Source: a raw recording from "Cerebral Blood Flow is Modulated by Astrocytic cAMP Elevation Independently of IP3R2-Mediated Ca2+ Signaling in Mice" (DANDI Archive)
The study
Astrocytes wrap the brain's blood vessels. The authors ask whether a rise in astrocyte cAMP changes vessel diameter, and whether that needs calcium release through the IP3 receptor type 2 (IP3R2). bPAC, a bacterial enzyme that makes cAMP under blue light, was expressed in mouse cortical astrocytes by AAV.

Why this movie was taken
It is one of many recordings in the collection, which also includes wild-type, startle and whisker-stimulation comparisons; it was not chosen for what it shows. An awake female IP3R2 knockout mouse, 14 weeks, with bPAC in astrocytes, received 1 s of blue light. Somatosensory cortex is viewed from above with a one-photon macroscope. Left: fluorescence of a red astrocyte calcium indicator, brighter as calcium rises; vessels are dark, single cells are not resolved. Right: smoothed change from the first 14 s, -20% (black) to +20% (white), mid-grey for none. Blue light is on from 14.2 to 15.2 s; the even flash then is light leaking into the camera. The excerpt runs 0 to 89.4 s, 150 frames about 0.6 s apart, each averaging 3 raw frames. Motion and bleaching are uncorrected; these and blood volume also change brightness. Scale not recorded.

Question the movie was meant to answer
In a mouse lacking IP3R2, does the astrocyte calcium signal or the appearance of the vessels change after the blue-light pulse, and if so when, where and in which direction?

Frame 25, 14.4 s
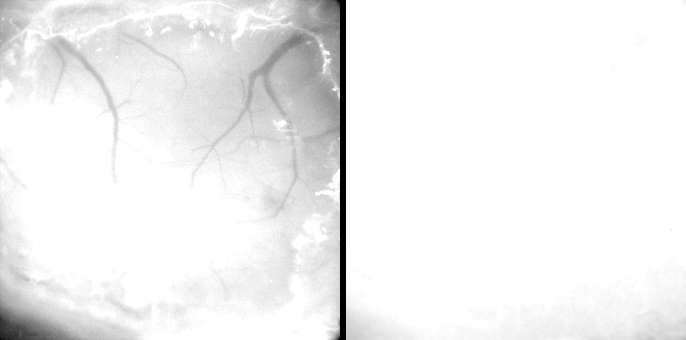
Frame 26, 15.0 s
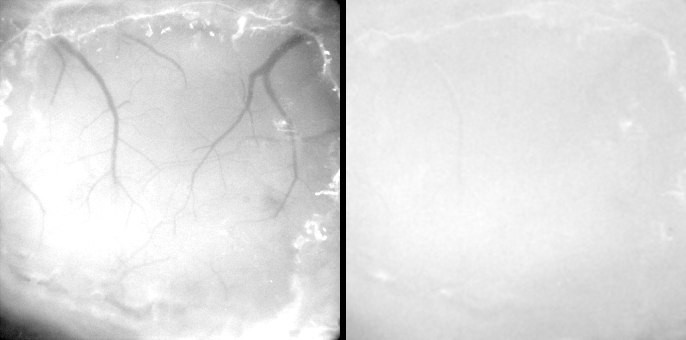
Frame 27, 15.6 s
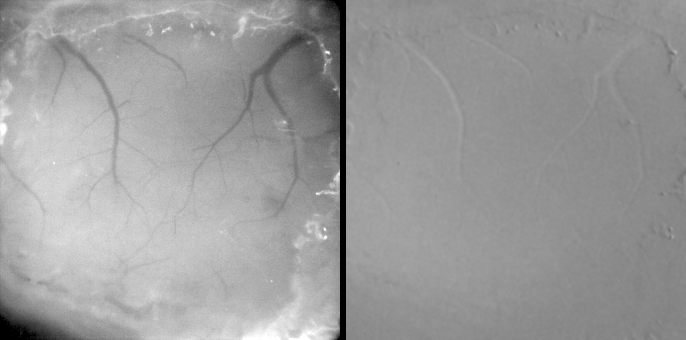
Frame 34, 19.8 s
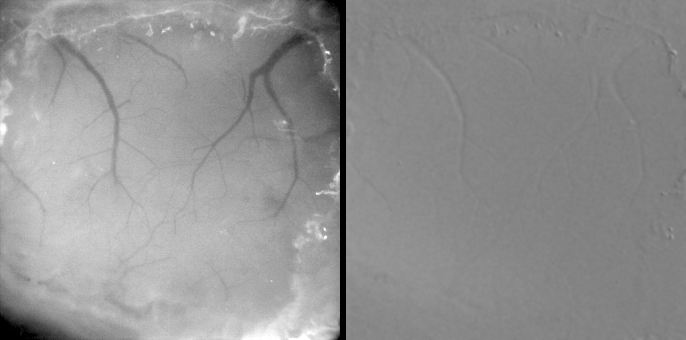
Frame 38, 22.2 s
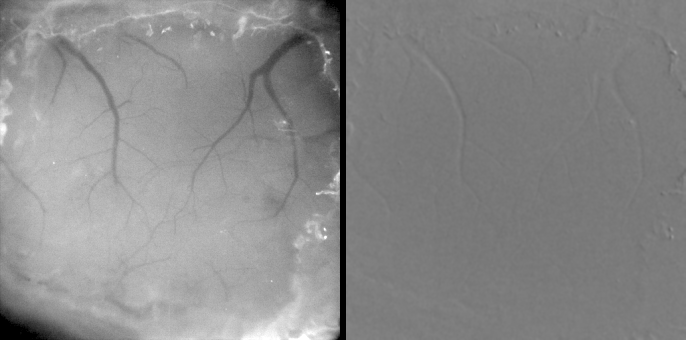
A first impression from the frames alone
Astrocytes lacking IP3R2 show a local, stationary signal rise after the light that holds about four seconds, then ends while cAMP should still be high. The patch is about 5% above baseline in the first readable frame, against 1-2% around the forked trunk. It holds to 19.2 s with a small dip, and no longer stands out by 22.2 s. It neither spreads nor travels, and the tissue shift outlasts it. Inference: a brief calcium entry, or release through another store route, that stops or desensitises while bPAC is probably still making cAMP. A local rise that follows the onset of cAMP, and not its level, would be unexpected. Alternatives are blue-light effects on the red indicator, a pH change, or uneven bPAC expression and illumination.

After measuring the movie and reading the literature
Brief local calcium-like glow in IP3R2-lacking mice
After one second of blue light, all four recordings opened from mice lacking the main astrocyte calcium-release receptor show a small, fixed patch of brighter indicator signal that fades within seconds, but without a light-only control nobody can tell from these movies whether it is calcium driven by cAMP.

The tests that would settle this cannot be run: no movie has blue light without bPAC, a calcium-insensitive fluorophore or a cAMP sensor. What follows shows a signal, not its cause.

After the pulse, the lower-left cortex of this IP3R2 knockout mouse brightens about 5%, against 1-2% around the forked trunk, and the excess fades by about 22 s. Relative to the right-hand cortex it peaks at 3.83% at 16.8 s, against a largest spontaneous difference of 0.75%. It survives motion correction in the unsmoothed panel and does not travel.

It occurs in four of four knockout recordings, from at least two animals, in the same camera position, peaking at 16.2-18.6 s. The single wild-type recording shows a larger, longer response: at 25-30 s its patch contrast is 0.41 of peak, against -0.11 to 0.02 in knockouts. The ending is not uniform: three knockouts still show 0.3-0.9% near 24 s. The one movie without blue light shows at most 0.26%.

The place is less informative than the reader supposed. Spontaneous pre-light fluctuations have the same map once the global mean is removed (0.85-0.97). The patch reveals a standing gain field, from expression or optics. It does not follow the light leak (0.43-0.47 in knockouts, -0.74 in wild type).

Blood volume is a poor source. Spontaneous brightenings raise vessel contrast, predicting +0.13 to +0.67% during the patch; the four knockouts gave +0.20, -0.40, -0.22 and -0.20%. Photoactivation that merely decays also fits poorly: with R-GECO1's half-life 17% of the first value should remain at 18.0 s, whereas 0.99, 2.66, 1.24 and 2.26 times it was seen. But growth after the light is strong in only two of four, the indicator is unnamed, and a slow photoproduct or an arousal response remains possible.

I judge IP3R2-independent astrocyte calcium the best account, about 50%. That cAMP drives it, that it is entry or store release, and that it stops while cAMP is high are inference; bPAC currents in neurons halve 10 s after peak, and haemodynamics may hide a remaining tail.

The nearest work opened is calcium responses to optoβ2AR in cultured astrocytes; astrocyte photoactivated cyclase effects that persist without IP3R2 are also in print. The source paper could not be read and may plot these traces. What could be new is the brief knockout response beside the longer wild-type one, a lead resting on one wild-type recording.

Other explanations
(1) Blue-light photochemistry of the red indicator (about 20%). For: blue light photoactivates R-GECO1; indicator unnamed; the reference falls quickly after the pulse in the main movie, 2.2 to 0.9%; in the main movie and 108 most of the rise is present in the first readable frame. Against: continued growth in 113 and 109. A slow photoproduct is not excluded. (2) Arousal or visual startle to the flash (about 15%). For: the main animal moved at the light; the spontaneous map matches the patch, as any brain-wide drive through the same gain field would. Against: no comparable shift in 113, 108, 109; no patch in the startle movie, but startle times and effectiveness are unknown, so this null is weak. (3) pH, or blood volume acting on the capillary bed without visible vessels (about 12%). For: late vessel contrast and the small negative patch contrast in the main movie and 113 show that haemodynamics or bleaching shape the tail. Against: the vessel test above; blue light in naive mice dilates arterioles without an astrocyte calcium rise, which should dim this channel (inference). (4) Uneven irradiance alone (about 3%). Leak maps correlate 0.43-0.47 with the patch in KO, -0.74 in WT; leak is an imperfect irradiance map.

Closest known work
Nearest opened: PMC4169180 (passages): optoβ2AR calcium responses in cultured astrocytes, with a suggested cAMP-Epac-PLC link. Same: light-driven cAMP pathway followed by astrocyte calcium. Differs: culture, receptor not bPAC, IP3R2 present. Left as new, if real: a brief in vivo signal after bPAC in IP3R2 knockouts. PMC12554215 (opened, passages): PAC in cortical astrocytes raises blood flow; its LTP persists in IP3R2-/-; red-light PAC, no calcium imaging after PAC in the passages read. PMC3586699 (opened, passages): R-GECO1 blue-light photoactivation, absent in RCaMP. PMC5290324 (opened, passages): light alone dilates arterioles, endfoot calcium -4±1%. PMC8522238 (opened, passages): bPAC response kinetics in neurons. PMC10487464 (opened; hits only in its reference list): Gq-evoked astrocyte calcium and flow; cites Srinivasan 2015 on residual calcium in Ip3r2-/- astrocytes, not opened. PMC5544736 (opened, passages): bPAC-evoked cAMP in HeLa cells. PMC13355343 (opened, passages): noradrenergic calcium-cAMP crosstalk, mainly calcium to cAMP.

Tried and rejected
Motion, saturation and panel smoothing: same course in the motion-corrected, unsmoothed left panel. Three-frame averaging (0.6 s) can mix pulse light into frame 26 but not create growth in frames 28-32; excerpting cannot create it, though frames before 15.6 s are unreadable and the onset is hidden. Travelling wave: maps stationary. Irradiance-only map: weak match in KO, opposite in WT. Measurements against my reading: growth after light is marginal in 2/4 KO; regression gain maps were inconsistent (0.77, 0.84, 0.22, 0.28 with the KO patch) and the principal components that replaced them favour the left-right axis by construction; spontaneous maps include vessels; vessel contrast in the main movie is positive (+0.20%), not negative; the ending is not uniform: 113 has a second bump of 1.2-1.3% at 22-23 s, and patch contrast at 23.4-24.6 s is still 0.87, 0.58, 0.34% in 113, 108, 109. The vessel test is well calibrated in 114 and 113 (r 0.72, 0.60), weakly in 108 and 109 (0.36, 0.25), and measures brightness, not diameter.

